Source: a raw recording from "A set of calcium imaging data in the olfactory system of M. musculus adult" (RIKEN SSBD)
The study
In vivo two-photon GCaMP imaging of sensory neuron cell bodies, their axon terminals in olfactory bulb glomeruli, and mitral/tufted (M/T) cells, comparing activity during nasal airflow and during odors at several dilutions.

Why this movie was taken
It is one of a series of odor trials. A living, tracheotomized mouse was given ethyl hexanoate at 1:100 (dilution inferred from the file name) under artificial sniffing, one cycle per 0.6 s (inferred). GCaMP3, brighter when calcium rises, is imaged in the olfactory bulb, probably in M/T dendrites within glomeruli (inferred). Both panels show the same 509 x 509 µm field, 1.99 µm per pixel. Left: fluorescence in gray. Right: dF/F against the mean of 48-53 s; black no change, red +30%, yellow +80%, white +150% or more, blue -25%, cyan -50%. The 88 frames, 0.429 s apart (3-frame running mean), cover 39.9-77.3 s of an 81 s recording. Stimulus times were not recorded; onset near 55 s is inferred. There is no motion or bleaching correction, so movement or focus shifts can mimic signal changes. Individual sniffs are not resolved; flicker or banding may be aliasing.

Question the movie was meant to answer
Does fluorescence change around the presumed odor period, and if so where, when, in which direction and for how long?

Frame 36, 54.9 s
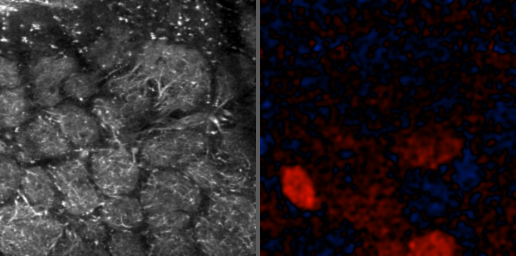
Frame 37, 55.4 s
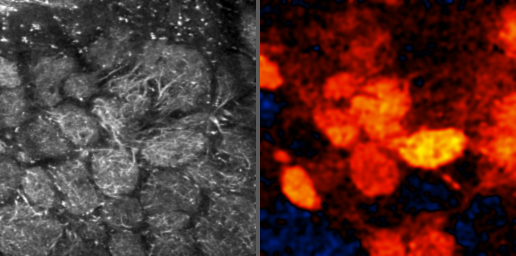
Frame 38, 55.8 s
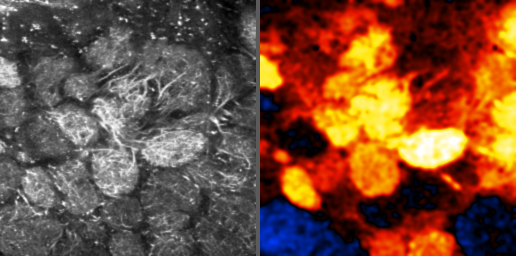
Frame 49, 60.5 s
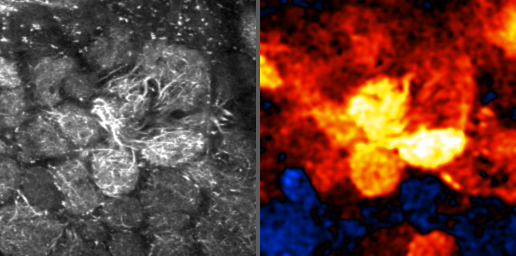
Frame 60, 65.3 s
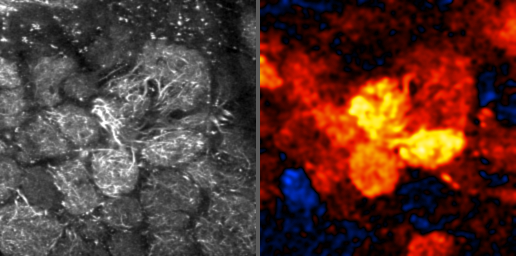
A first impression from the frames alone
One glomerulus signals on, off below reference, then on again after presumed odor end. Seen: it leads the onset at 54.9 s, reaches about 70%, falls below reference by about 57.5 s, stays about 10-12% low until about 70 s, then climbs to nearly 60% at 73-74.7 s and eases by 77.3 s. The notes report the same schedule in two repeat trials. The second rise starts about 3 s after the 67-68 s reversals elsewhere, so it is not a simple immediate off response. Inference: high-affinity sensory neurons may enter depolarization block at high odor and recover as concentration falls through their working range; the delay would then be odor clearance time. Delayed rebound from inhibition is the main alternative. If block is right, M/T tufts receive two separate on signals for one stimulus.

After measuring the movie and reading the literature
One odor spot fires twice, silent between
During a strong fruity smell, one small processing unit in a mouse's olfactory bulb lit up for about two seconds, went darker and quieter than at rest for about 13 seconds, then lit up again about 3 seconds after a neighboring unit had abruptly switched off, in all three recorded trials.

The cause cannot be decided here: terminal imaging, lower dilutions, an odor trace and GABA blockers are absent, and the one indirect test, that early responders recover last, came out against the simple affinity account.

A glomerulus gathers input from sensory neurons of one receptor type and passes it to mitral/tufted dendrites, whose calcium is probably what is imaged (inferred). One small oval glomerulus, in 3 of 3 trials, turns one long strong odor into two signals. Its core rises by 105-129%, drops below its resting level at 57.4 s, stays 18-22% below it until about 70 s, crosses back at 70.9-71.2 s and peaks again at 87-91%. The sequence is as first reported; the amplitudes are larger. The reported lead at onset is not secure, because lower rows are probably scanned later; corrected, it is under one frame.

Blind tiling sharpens the claim. Of 332 excited tiles, 45 show a second rise in every trial, in six clusters. Only six tiles combine a burst, a below-baseline gap and a second rise, and all lie in the oval. The glomerulus is also quiet in the gap: fluctuation shared by its interleaved halves falls from 2.3-2.4% to 0.2-0.6%, while unshared noise hardly changes. Elsewhere the typical ratio is about one, although some other tiles also quieten.

Could processing have made it? The three-frame mean blurs about 1.3 s and cannot make a 13 s gap. The baseline choice sets the zero but not the two peaks, and the sequence is in the gray fluorescence. Drift is below 0.4 pixel. Only 39.9-77.3 s is shown, so the end of the second response is unseen.

A neighbor's sharp fall at 67.6 s suggests odor offset (inferred). The lower-left corner is released from suppression at about 66-67 s, but a second suppressed area recovers mostly at 69-70 s, so the oval's delay is longer than theirs without being wholly separate.

I slightly favor failure of sensory input at high concentration, by block or adaptation, recovering as odor clears. Glutamate imaging supports input-driven suppression (PMC8059884). Block after a burst is documented, chiefly in OMP-knockout receptor neurons (PMC7198493). Inhibition is almost as likely: it explains weaker responses of sensitive glomeruli at high concentration (PMC11908152), and active neighbors outlast the odor. Quietness fits both.

New, beyond PMC8059884, is the complete sequence in one glomerulus of one field, probably one animal; the source paper could not be read.

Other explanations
1. Bulb inhibition with slow release or rebound, about 40%. For: some neighbors are still +100% or more at 70 s, so lateral inhibition could outlast the odor; the late-released second suppressed area; PMC11908152 explains falling responses of sensitive M/T glomeruli at high concentration by inhibition. Inhibition can also quench fluctuation. Against: the corner is released about 4 s before the oval; the second rise is nearly as large as the first burst, large for rebound alone.
2. Receptor-level inhibition or partial antagonism at high dose, or an impurity with other clearance, about 10%. The shape fits; no direct test.
3. A second odor pulse, valve or airflow change near 70 s, about 4%. For: fixed timing in three trials. Against: second rises are staggered over about 69-73 s and other glomeruli decline smoothly.
4. Motion, focus, averaging or display, below 1%.
Depolarization block and plain adaptation cannot be separated here.

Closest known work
Nearest opened: PMC8059884, glutamate imaging on M/T dendrites. Same: high concentration turns sustained input into strongly adapting input; biphasic excitation-suppression in 26 of 748 glomerulus-odor pairs; calcium suppression tracks glutamate suppression. Differs: odors of 2-4 s, and no second rise after offset in the passages read. What is left as new: the full burst, below-baseline quiet gap and delayed second rise in one glomerulus, 3 of 3 trials.
PMC11908152 (opened): sensitive M/T glomeruli respond less at high concentration, explained by inhibition. Differs: across separate concentrations, not within a trial.
PMC7198493 (opened): mouse receptor neurons silenced by depolarization after a burst, then recovering. Differs: silencing in OMP knockouts; not bulb glomeruli.
PMC8474650 (opened): M/T adaptation beyond input; repeated pulses.
PMC4585128 (opened): 30 s odor habituates later responses, partly peripheral.
PMC6397952 (opened): some M/T cells respond to concentration decrements on sniff scale.
PMC7335155 (opened): antagonism in OSNs, mixtures.
PMC3610170 (opened): apparent offset responses from sniff bursts in awake mice; sniffing here is artificial (inferred).
PMC6666444 (Lecoq 2009): not openable, known only from citations in PMC8059884.

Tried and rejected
- Drift, saturation, duplicate frames, neuropil spill: none explains it.
- Photon noise as cause of the fluctuation loss: rejected by the split-half test.
- 'It leads the onset': within one frame after raster correction.
- 'Second rise in one glomerulus only': rejected; 45 of 332 excited tiles, 6 clusters. The below-baseline gap is the oval's alone.
- 'All other suppressed glomeruli recover at 67-68 s' (my earlier wording): rejected; true of the lower-left corner, not of the area near y 180-204, x 144-168.
- Fluctuation loss as unique to the oval: strongest there, but some other tiles fall to 0.35-0.46 without the sequence.
- Early onset predicts late recovery: came out against.
- Baseline fluctuation as a sniff alias: the expected alias is near 0.66 Hz; the oval's peak is near 0.41 Hz, so not shown. Its correlation between trials is weak (0.22, -0.03, 0.32).
- The same sequence in open papers: not found in 10 searches.

